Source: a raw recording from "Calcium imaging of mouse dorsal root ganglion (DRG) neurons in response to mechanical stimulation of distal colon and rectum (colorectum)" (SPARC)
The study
The authors image sensory neurons in mouse DRGs kept ex vivo and still connected to the colorectum, to characterise their responses to mechanical and chemical stimuli and map where responding neurons lie.

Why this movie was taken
It is one of many routine recordings across ganglia, mice and stimuli, not chosen for what it shows. It films the T13 DRG of mouse 20200930 (saline group); the file name indicates graded distension (steps from 15 to 60 mmHg). VGLUT2 neurons express GCaMP6f (brighter when calcium rises); widefield. Only a small share of a ganglion's neurons serve the colon. Left: fluorescence as deposited, reduced in size. Right: same field, aligned, each spot's rise over baseline relative to its surroundings (black none, white 6%), lightly smoothed in space and time; it hides field-wide changes, and movement, focus shifts or debris can light it up. Rings or crescents during shifts are probably dust. One frame in 7 of 1225 is kept (175), so brief events can be missed. No time stamps, stimulus times or scale; complete recordings in the series last about 30 to 35 s.

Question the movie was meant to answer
Do any neurons in this ganglion change calcium during colorectal distension, and if so which, when and for how long?

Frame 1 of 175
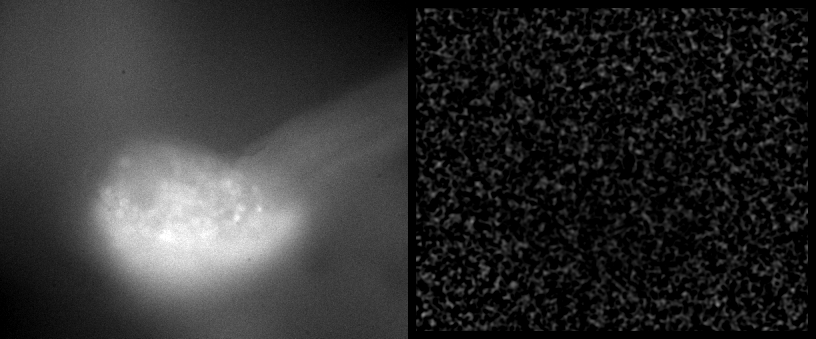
The T13 dorsal root ganglion holds the cell bodies of sensory neurons, each with one axon that splits, one branch running out to the body and the other to the spinal cord. A few of these neurons should serve the colorectum, probably through splanchnic nerves. From other work, stretching the gut wall opens mechanosensitive channels in afferent endings, and the spikes travel along the axon and can invade the soma, where voltage-gated channels admit calcium. GCaMP6f in the VGLUT2 neurons, which are most glutamatergic afferents, reports that entry, so distension should pick out the scattered somata wired to the colon, with higher pressures possibly recruiting higher-threshold ones.

At this moment the ganglion appears to be at rest. Its rounded somata are packed in the bright body, with a dimmer tapering nerve or root leaving it, and a few cells along the upper and side margins stand out. Their steady brightness probably reflects reporter level, resting calcium or depth of focus, and does not itself show firing; deeper cells blur into a general glow. The change map holds only fine grain, as strong outside the ganglion as within it, with no soma-sized rise, so no neuron is detectably responding yet.

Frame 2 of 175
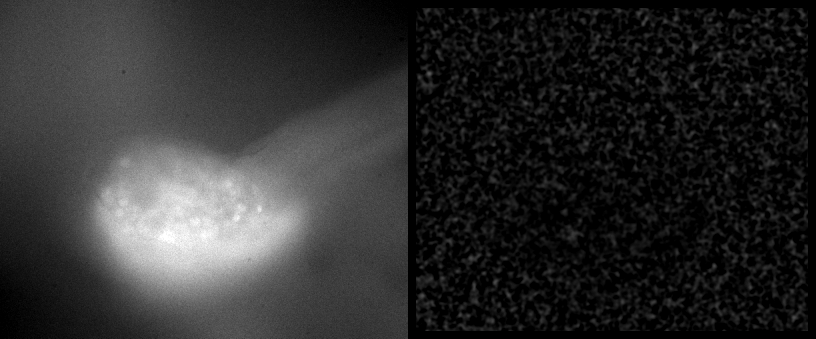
The ganglion's neurons stay quiet over this interval, with no soma brightening beyond the noise in the change map and the same marginal cells standing out at the same brightness. If this recording has the usual length, about a fifth of a second has passed. In other neurons GCaMP6f can rise measurably within that time during a burst of spikes, so a strong volley reaching a soma in focus would probably have begun to show. The silence means either that the colon is not yet being stretched enough to drive afferents that have their cell bodies here, or that any spikes are too few, or in cells too deep, to lift the signal. In a similar widefield preparation, with every frame kept at 100 per second, single spikes were resolved in L6 somata up to about 4 Hz (PMC6513768). Here, with one frame in seven kept and smoothed, an isolated spike could still be lost.

The grain has faded evenly inside and outside the ganglion, which points to the smoothing over time rather than to falling calcium.

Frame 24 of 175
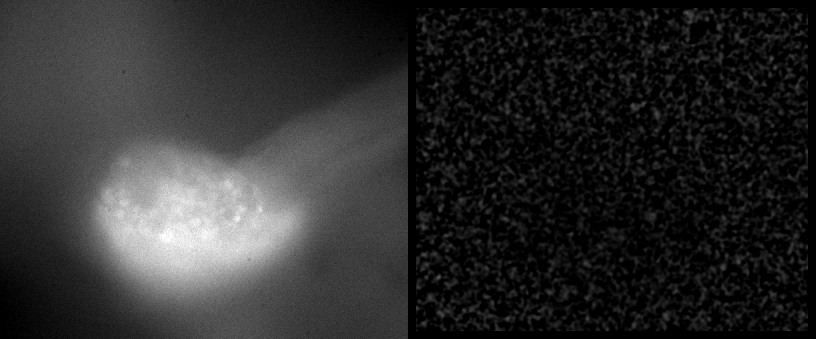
The ganglion's neurons remain mostly at rest over about four more seconds, if the recording has the usual length. No soma fills with a compact calcium rise, and the marginal cells keep their brightness. One faint patch outlasts the grain: the edge of the brightest cell group, low in the centre, rises by up to about 2% for roughly a second and a half early in the interval, then fades. A blurred, weakly firing cell is possible. However, the patch is irregular and follows the group's outline, and the tissue shifted slightly just beforehand, so an edge effect is at least as likely. Elsewhere the grain is weaker over the bright ganglion than around it, as expected where more light is collected, so a modest rise in a focused soma should stand out better there.

The longer silence says more than the previous note could. GCaMP6f signals in neurons usually take a good fraction of a second or more to decay, so a strong burst should have outlasted the gaps between kept frames. Probably the colon is still undistended or at a low pressure step, but this ganglion may simply have few colonic afferents in focus. Without stimulus times, the quiet cannot be read as a failure to respond.

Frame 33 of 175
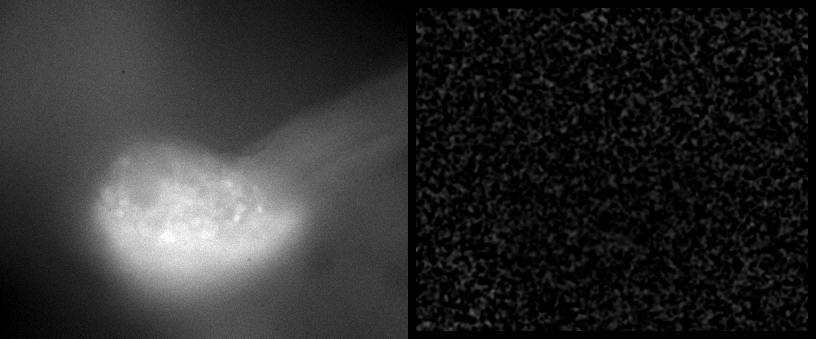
The ganglion's neurons stay at rest for roughly another one and a half seconds, if the recording has the usual length. The marginal somata hold their brightness. A faint streak low in the ganglion is no stronger than the grain around it and lacks the compact, rounded shape of a filling soma, so I would not call it a calcium response.

The lack of scattered rises also suggests that little spontaneous firing strong enough to detect is reaching the focused cells. That fits other work, in which many colorectal afferents are silent or fire only sparsely until the gut wall is stretched. A quiet background would make a later distension-driven rise easier to recognise, but slow firing could still go unseen here. Whether the colon is undistended or already at a low pressure that these neurons ignore remains open.

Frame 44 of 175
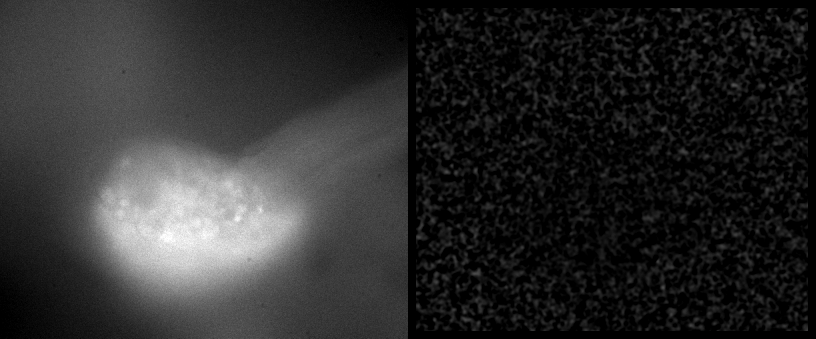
The ganglion's neurons show no detectable calcium rise over about two more seconds, if the recording has the usual length. The marginal somata keep their brightness, and the faint streak noted low in the ganglion has not persisted, which supports reading it as noise. The largest fluctuations now lie mostly over the nerve and the dim surroundings rather than the packed somata, and they change from moment to moment, so they do not mark firing cells.

About eight seconds have probably passed without a response. In other work, low-threshold colorectal afferents often fire at the onset of a stretch and many keep firing while it is held, so a strongly driven one in focus should have been caught. Either no effective pressure step has yet come, or the colonic neurons here are few, out of focus, higher in threshold or firing too slowly to show.

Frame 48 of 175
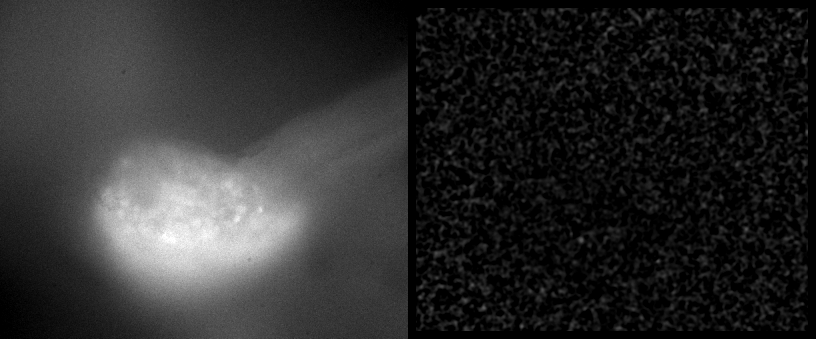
One neuron low in the central ganglion has probably begun to fire weakly. Over about 0.7 s, if the recording has the usual length, a small rounded spot lifts to nearly 2% in the middle of the recording's brightest cell group, having been at the grain until about half a second ago, and then holds its level and place. A modest spike volley reaching that soma would look like this, with calcium entering through voltage-gated channels and GCaMP6f brightening in one cell while its neighbours stay dark.

Movement is an unlikely cause. The tissue hardly shifts over this interval, and a shift should light several bright edges together. The spot is also stronger and longer lasting than fluctuations elsewhere over the ganglion, although smoothing over time can stretch a brief event.

The rise is small, so only a few spikes or a low rate may be needed to explain it. A first, low distension step reaching this afferent's threshold would fit, but spontaneous firing would look the same, and stimulus times are missing.

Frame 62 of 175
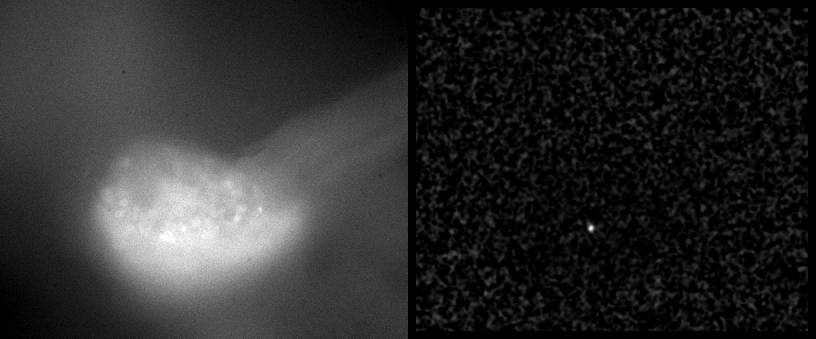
A second neuron low in the central ganglion has now fired strongly, giving the recording's clearest calcium rise so far. The soma was barely above the grain about 0.6 s ago (if the recording has the usual length) and is now a compact, rounded spot at about 5%, near the top of the map's range, while most neighbours stay dark. A quick rise in one cell fits a spike volley invading the soma and opening voltage-gated calcium channels. The true change is probably larger, because out-of-focus light from deeper cells dilutes it. Movement is less likely, since the tissue holds still as it rises and the brighter marginal somata do not light at their edges.

The earlier candidate is a different cell, a soma or two away. Its signal stayed near 2% for well over a second before fading, too long for a passing fluctuation, and a weaker signal lingers at the same place. It probably fired weakly first.

Distension steps exciting colonic afferents would explain both, but without stimulus times spontaneous activity remains possible. Whether the new rise persists or quickly decays should show if firing is sustained.

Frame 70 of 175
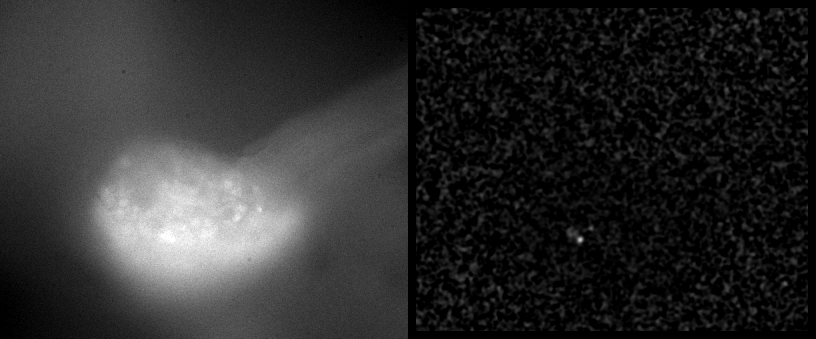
The neuron that signalled weakly a few seconds ago has now fired strongly, just as calcium in the cell that burst first falls back. The burst cell peaked near the start of the interval, halved within about 0.8 s (if the recording has the usual length) and is now at about a third of its peak. That answers the last note's question: it looks like a brief burst, with calcium being pumped out and buffered once spiking slowed or stopped, and not sustained firing. The other soma, a soma or two away, climbed while the first was still bright and is still strengthening. It occupies the place of the earlier faint spot, so that was probably this cell's own weak response. Both held their positions and overlapped in time, so one cell drifting cannot explain them. A dim, diffuse patch beside the second soma grows with it, and may be its scattered light or a deeper neuron.

Two neighbours firing strongly within about a second suggests a shared drive, plausibly a distension step recruiting afferents of different thresholds. The lag seems too long for axonal conduction differences alone over a few centimetres. Coupling through satellite glia is a less likely alternative: in naive mice in vivo these glia showed no calcium responses time-locked to neuronal firing (PMC11024818).

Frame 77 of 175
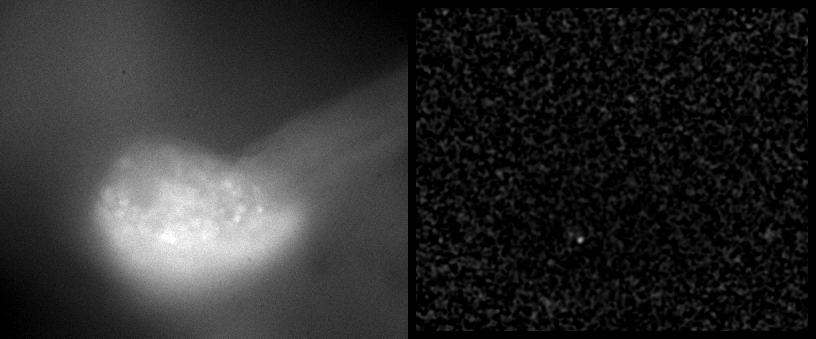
The second neuron has passed its calcium peak, and no new soma has joined it. Its signal climbed to about 5.6% for another half second, if the recording has the usual length, then fell over the next second to roughly 60% of that, still a distinct spot. A rise that turns into a smooth fall fits a spike burst whose rate has dropped, so that pumps and buffers begin to outpace entry through calcium channels. The soma that burst first has almost sunk into the grain, some three seconds after its peak.

The diffuse patch beside the second soma was strongest while that soma was near its peak and weakened as it dimmed. Light scattered from the active cell would do that, so a separate deeper neuron is not needed, though one firing alongside remains possible.

Two neighbouring neurons have therefore fired strongly within about two seconds of each other, one briefly and one for longer. Splanchnic pathways include many mesenteric afferents that adapt rapidly to distension, while colonic muscular afferents in this pathway adapt faster than pelvic ones (PMC6288476), so such fading could happen during a held step. A brief stimulus ending would look the same.

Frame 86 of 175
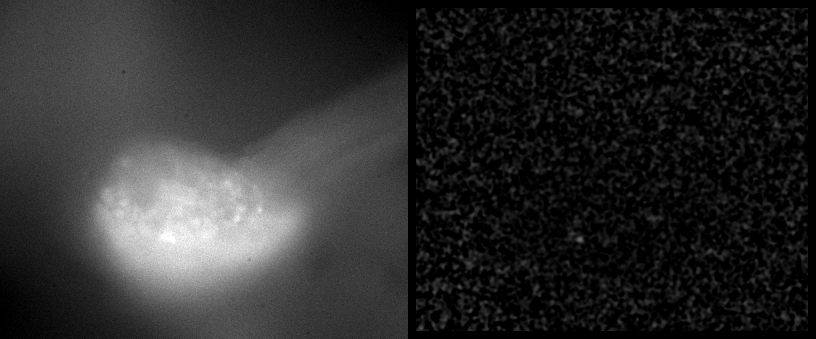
The second neuron has not fully recovered: its calcium fell a little further and then levelled off near 2.3%, about 40% of its peak, leaving a small, dim but distinct spot in the same place for more than a second, if the recording has the usual length. The first soma, by contrast, fell smoothly to the grain, so the two neighbours are behaving differently.

GCaMP6f alone should release its calcium faster than this; in similar L6 somata it separated single spikes up to about 4 Hz, while faster trains fused into a raised level (PMC6513768). Either the neuron is still firing at a lower rate, with each spike topping up calcium, or its soma is clearing the load slowly, for example as mitochondria release what they took up. The spot dims and partly regains strength near the end, which would favour renewed spikes, but the change is close to the flicker. A weak glow persists beside it.

No other soma has joined. Continued firing would suit an afferent that adapts only partly during a held distension, but that is a guess.

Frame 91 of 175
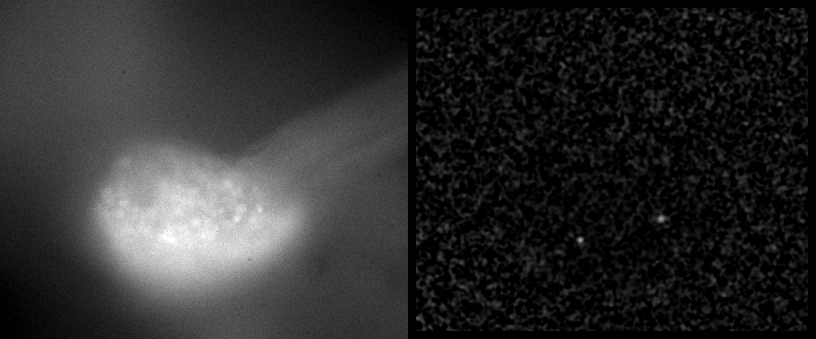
A third neuron has probably begun to fire, at the nerve-side end of the ganglion, while the second neuron's calcium has risen again. Over about 0.9 s, if the recording has the usual length, a faint patch spanning this soma and the flank of a bright neighbour gives way to a compact spot that strengthens steadily past 3% and has not yet peaked. The second soma goes from a dim remnant to nearly 4% within about 0.4 s, then slips back slightly. That favours renewed spiking in this cell over slow clearance, the choice left open in the last note.

The two cells lie many soma widths apart, so spread through local satellite glia is unlikely. A shared peripheral drive, perhaps a new or continuing pressure step, fits better. A focus or position change is an unlikely cause, since the tissue stays still and equally sharp and the bright marginal somata stay dark in the map. A broad, faint glow is also emerging at the ganglion's lower flank, too diffuse to assign to a cell.

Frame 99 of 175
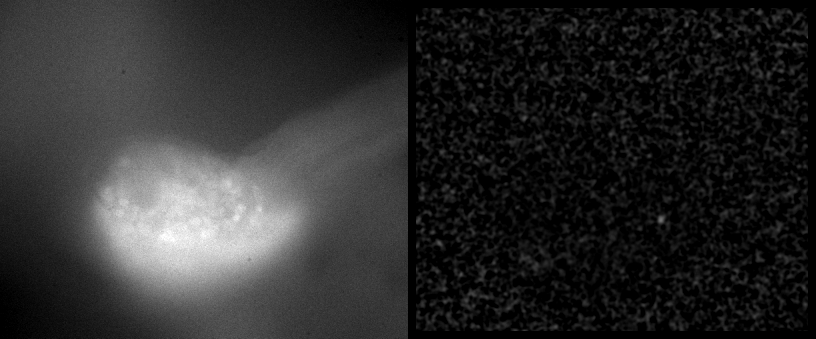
The second neuron's firing has dropped away, and the third has peaked and begun to recover. The second soma's calcium falls steadily, from about 3% to under 1% over a second and a half, if the recording has the usual length, leaving a faint trace that may not be full recovery. Since the cell clears to below its earlier remnant this readily, that remnant was more likely topped up by continued spiking than left by slow clearance, though a larger load might clear more slowly.

The third soma keeps brightening as the second fades, holds near 4% for roughly half a second, then drops to a little over half its peak, still a clear spot. The same compact place rising and falling while the tissue stays sharp fits a spike volley that has slowed, not a focus shift.

The broad glow at the ganglion's lower flank strengthens mid-interval and then weakens. It spans a few soma widths and built up before any tissue shift, so it is probably one or more deeper neurons blurred by overlying tissue. The staggered timing suggests afferents with different thresholds or adaptation rates, but whether the colonic pressure changed is unknown.

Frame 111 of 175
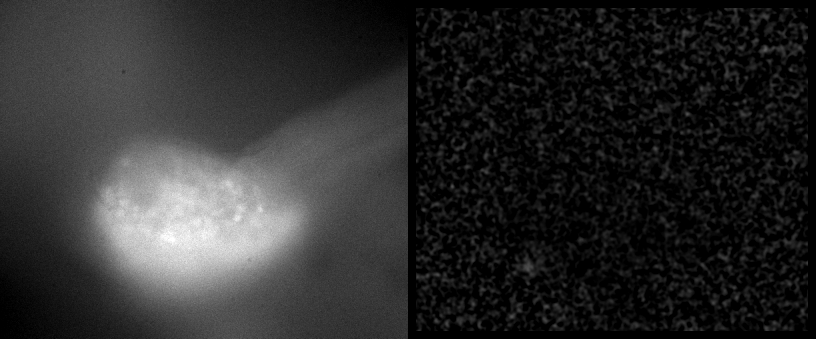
The third neuron is winding down without falling fully silent, while the deeper activity at the ganglion's lower flank continues. The third soma briefly regained brightness, fell to about 1% within 0.8 s, if the recording has the usual length, then rose slightly once more and ended near 1%. These small rebounds suggest a few late spikes topping up calcium while pumps and buffers clear the load. No new focused soma has risen. The first neuron is dark, and the second holds a trace of under about 1%, a little above its level at the start of the movie, so very sparse firing there cannot be excluded.

The low patch keeps returning to the same place for the full 2.2 s or so, fading midway and ending a little brighter and more compact. Repeated low-rate firing would fit, as in a slowly adapting afferent during a held stretch. However, it lies in the blurred margin, where brightness falls steeply, so slight tissue movement, some of which did occur in this interval, could contribute, although no band has lit along that edge.

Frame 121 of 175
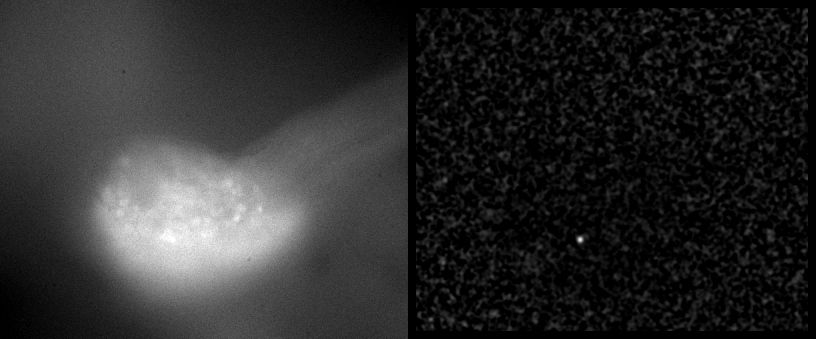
The second neuron has now fired strongly again. Its soma lifted above its faint residue, climbed to nearly 5% within about 0.8 s (if the recording has the usual length) and has held near that level for about half a second. The spot's centre matches the second neuron's earlier position, well away from the first, so it is almost certainly the same site, although two crowded cells cannot be fully separated. Such a rise in one compact spot fits a spike burst admitting calcium faster than pumps and buffers remove it, with continued spiking probably supporting the plateau. A focus shift is unlikely, since other bright somata stay dark in the map.

The third neuron also gave two weak responses of about 2% within this interval before returning to the grain, so it was still firing sparsely. The deeper patch weakens as the second soma brightens. A common drive, such as a new pressure step, would therefore have to affect these neurons differently, boosting one while the others drop out.

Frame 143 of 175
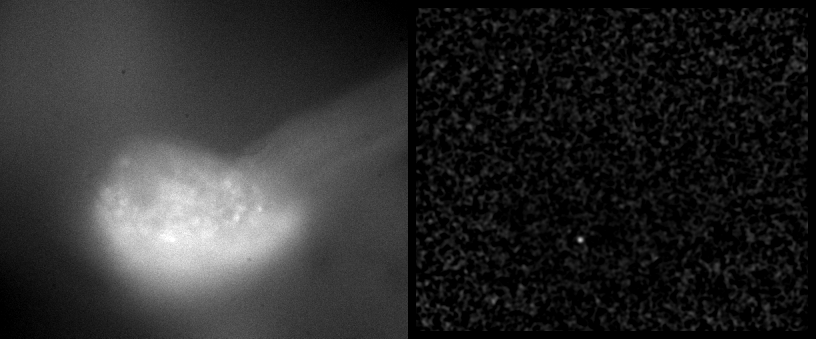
The second neuron has kept its calcium raised for about four more seconds, if the recording has the usual length, and is only now starting to recover. Its soma stays at about 5% for roughly the first three quarters of this interval, peaking near the start, then dims over the last second while remaining a distinct, rounded spot in the same place.

The first neuron's burst halved within about 0.8 s of its peak, so this much longer rise strengthens the case for sustained spiking. In similar L6 somata, spikes at 8 Hz fused into a raised level whose height only roughly followed the rate (PMC6513768), so the plateau probably reports steady firing of several spikes per second or more. The late decline probably reflects a slowing spike rate, though mitochondria releasing calcium after a large load could also prolong it.

No other soma joins it, and the third neuron and the deeper patch show no lasting rise, so a ganglion-wide disturbance is unlikely. The plateau is about as long as the 5 s pressure steps used in that related study, so a slowly adapting colonic afferent firing through one held step would fit, but without stimulus times that is a guess.

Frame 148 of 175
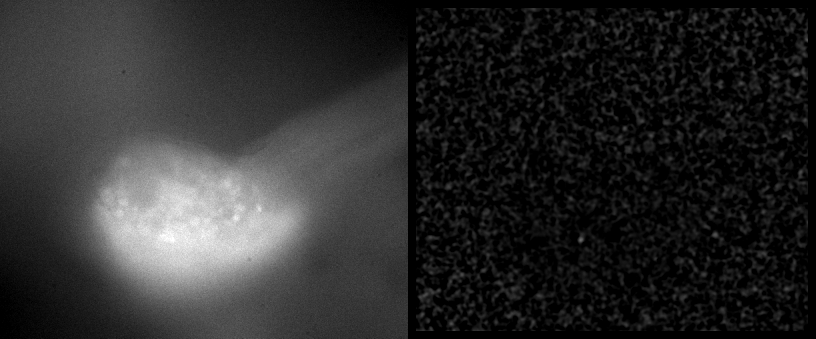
The second neuron is now clearly recovering: its calcium falls to about 2%, a little over a third of its plateau peak, in roughly a second, if the recording has the usual length, but has not reached baseline. The fall is steady, with no rebound, leaving a dim, distinct spot in the same place. This fits spiking that has stopped or dropped sharply, so pumps and buffers now outpace calcium entry. The remaining signal could be a few late spikes or the slower end of clearance after a long load, for example by mitochondria.

The fall is about twice as fast as the dimming just before it, which favours continued spiking over slow clearance for the long plateau. It is no faster than the first neuron's recovery, so a partial slowing of firing could also produce it. The third neuron stays dark and no other soma has joined. Falling colonic pressure or afferent adaptation could each explain the offset; stimulus times would be needed to tell.

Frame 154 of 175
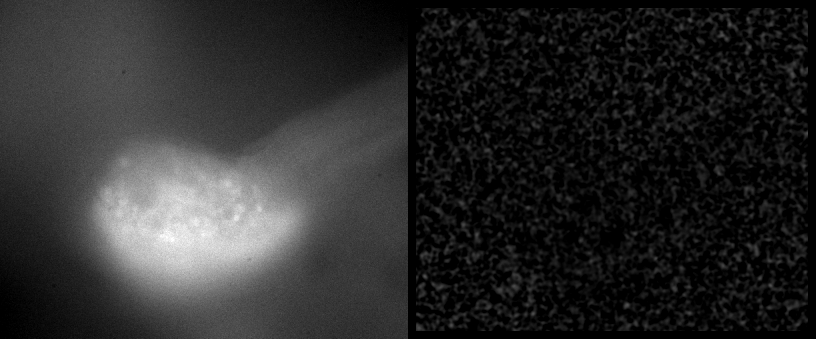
The second neuron's response is nearly over. Its remaining calcium signal keeps falling over about a second, if the recording has the usual length, from about 2% to 1%, more slowly than before and without rebounding, and is still just above the grain at the end. Pumps and buffers have cleared most of the load, and any spikes still arriving are few. The slowing tail leaves open either sparse late spikes or a slow final phase of clearance, such as mitochondrial release.

In all, this soma's calcium stayed raised for seven seconds or more in this bout, with about five and a half seconds above half its peak, far longer than the first neuron's burst. That pattern fits sustained firing that wound down, perhaps as colonic pressure was released or the afferent adapted.

A weak flicker beside a bright nerve-side cell lasted less than a second and lay to one side of the third neuron, so it does not clearly mark a firing soma. No other soma has risen.

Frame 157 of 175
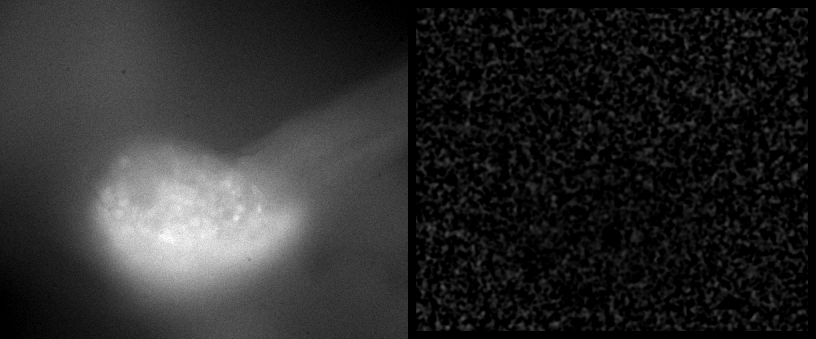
The ganglion's neurons are now all quiet. Over about another half second, if the recording has the usual length, the second neuron's last calcium signal sinks into the grain, completing a recovery that took about two and a half seconds from the start of its steep fall. It does not rebound, so this looks like a real end to strong firing and not a pause between bursts, although sparse spikes could still go unseen.

The nerve-side neuron and the deeper patch also show no rise. The faint specks that do appear lie mostly over the nerve and the dim surroundings and do not persist, so they do not mark firing cells. Silence at all the earlier responding sites would suit a colon no longer stretched enough to drive these afferents, but adaptation to a held pressure would look the same here.

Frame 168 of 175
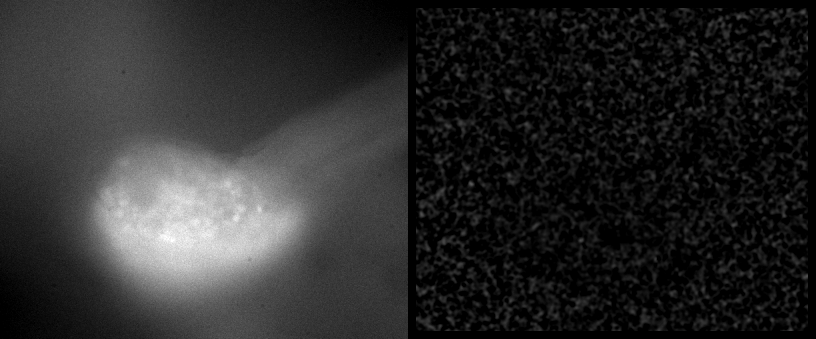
The strongly responding neurons stay quiet for about two more seconds, if the recording has the usual length, but two weak events break the lull. In the ganglion's upper flank, at the end away from the nerve, a small rounded spot rises to about 1.7% and fades over roughly a second and a half. Its shape, duration and place within the cell layer, without any sudden tissue shift, suggest a neuron giving a few spikes, though it is weak enough that I hold this loosely. Near the end, the second neuron's soma lifts again to a little over 1% at its usual position, perhaps a few more spikes.

The nerve-side neuron, the first neuron and the deeper patch stay in the grain. Strong firing in any of these should have left calcium lasting long enough to catch, so they have probably been silent or nearly so for several seconds. The main activity therefore looks like a bounded episode, which favours a stimulus that came and went, while the small events show that sparse firing continues. Still, without pressure times neither the quiet nor the weak firing can be assigned to an undistended colon.

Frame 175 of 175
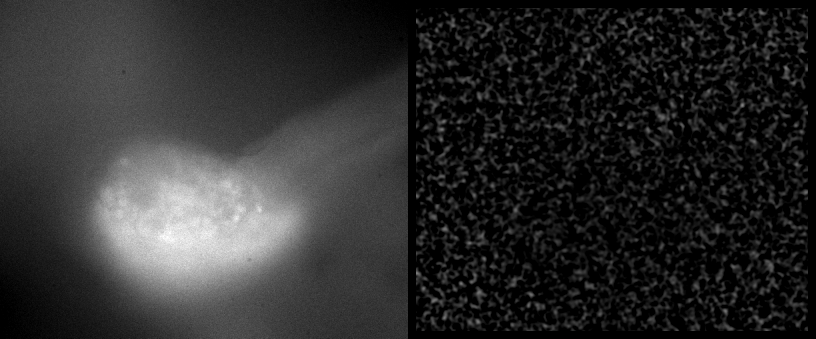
The ganglion's neurons end the recording quiet. The second neuron's small lift persists for the first half of this interval and then fades into the grain, consistent with a few spikes and quick clearance, and no other soma rises over roughly 1.3 s, if the recording has the usual length. The stronger grain in the last frame appears over empty surroundings as well as tissue, as in the first frame, so it probably reflects less smoothing over time at the end of the recording and not a late calcium rise.

Strong firing has been absent for about four seconds. It closes an active period of about 20 s, in which three focused neurons, and perhaps a deeper source, probably fired while most of the ganglion stayed dark. Their responses ranged from a burst with a half-width of little over a second to a rise lasting more than seven seconds. So sparse and varied a response would suit a few colonic afferents with different thresholds and adaptation rates. Without pressure times, however, the movie shows which cells probably fired, not that distension drove them.

